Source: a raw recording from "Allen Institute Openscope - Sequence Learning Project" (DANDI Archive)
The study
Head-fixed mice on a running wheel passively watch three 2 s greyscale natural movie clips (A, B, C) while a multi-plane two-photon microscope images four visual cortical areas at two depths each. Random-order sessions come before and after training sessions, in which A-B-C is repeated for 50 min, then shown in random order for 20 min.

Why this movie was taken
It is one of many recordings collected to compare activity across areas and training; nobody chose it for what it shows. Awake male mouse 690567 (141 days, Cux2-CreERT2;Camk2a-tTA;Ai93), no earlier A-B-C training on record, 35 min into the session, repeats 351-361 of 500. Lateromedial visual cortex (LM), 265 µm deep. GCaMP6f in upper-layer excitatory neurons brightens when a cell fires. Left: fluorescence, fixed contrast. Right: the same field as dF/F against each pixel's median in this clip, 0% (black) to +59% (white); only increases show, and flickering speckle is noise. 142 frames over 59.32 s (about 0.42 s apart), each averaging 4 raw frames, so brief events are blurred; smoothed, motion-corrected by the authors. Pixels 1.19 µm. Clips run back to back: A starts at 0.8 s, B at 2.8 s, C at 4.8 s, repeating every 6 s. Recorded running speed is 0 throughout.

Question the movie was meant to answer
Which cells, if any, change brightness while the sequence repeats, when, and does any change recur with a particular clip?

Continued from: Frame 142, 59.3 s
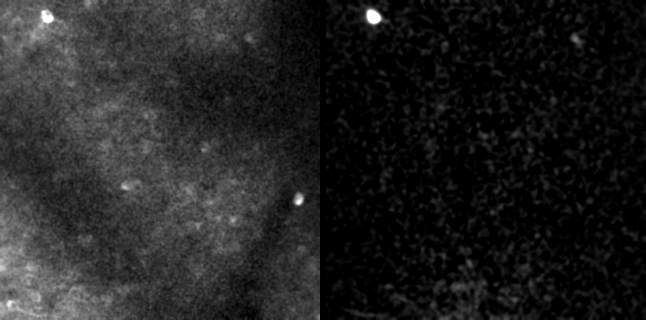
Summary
Upper-layer LM neurons receive visual drive from primary visual cortex and other inputs. Their spikes admit calcium, which GCaMP6f reports. Here cellular activity was sparse: a few cells at a time fired, mostly in bursts lasting about a second. The diffuse glow changed by only a few per cent, but it too followed the cycle, about 2% higher in mid B than in A. That could be neuropil activity, although stray screen light is not excluded.

The final comparison fixes identities. The "dominant" neuron beside the broad band (bright at 10-12 s) is the same cell at 16-18, 23.6, 28, 46, 52 and 58 s; the cell that led the first B was another. A small upper-margin neuron fired repeatedly in B; the compact cell bright at 51.7-55 s lies about 140 µm from it. The brightest resting neuron had two long bouts, about 29-37 s and 47-53 s. The mouse was stationary, so running cannot explain these changes. The image stayed aligned, and its resting texture changed noticeably only at 18.1 and 23.1 s, so focal shifts explain little.

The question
Yes, for at least two cells. The upper-margin neuron fired in eight of ten B clips, starting 0.7-1.4 s in and usually over before C; it missed the first and sixth, and once fired strongest in C (53.4 s). The dominant neuron fired clearly in seven, starting 0.7-1.3 s into B and often lasting past the middle of C; it was faint in the first B and absent in the sixth and seventh. For each, the alignment exceeded that in 10,000 reshufflings of timing within cycles. Two edge processes lit together in three B clips (21.9, 40.0, 58.1 s). A ring-shaped soma fired early in several A clips but also at one C onset. Most other cells did not recur. Ten cycles in a fixed order cannot say whether B itself or its place in the sequence matters.

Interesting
1. The two B neurons respond at a steady phase with gain varying from absent to saturated. Mouse V1 neurons also answer natural movies in brief, well-timed episodes of variable strength [PMC8397750]. I am confident of the recurrence, not the mechanism. Three days later, at the matching site, the margin neuron again favoured B, more weakly and with one strong A event; in one random-order minute neither showed a clear B response, perhaps because the plane differed. Average all repeats, and compare B after A with B after other clips.

2. The brightest neuron stayed active for about 6-8 s across clip boundaries. Its signal rose again during both bouts, at early B (33-34 s) and around a C–A change (48.8 s), favouring repeated spiking over slow clearance alone. Both bouts surged in C, but other C clips evoked none, so a state-driven bout is likelier. Compare pupil size and bout rates, and pair imaging with targeted electrical recording.

3. That neuron's dendrites darkened seconds before its soma in both bouts, and relit when the soma surged at 48.8 s. Dendrites may report only the strongest bursts, or clear calcium faster. The order is fairly secure, though somatic saturation hides the soma's early decline. Fast volumetric imaging would test it.

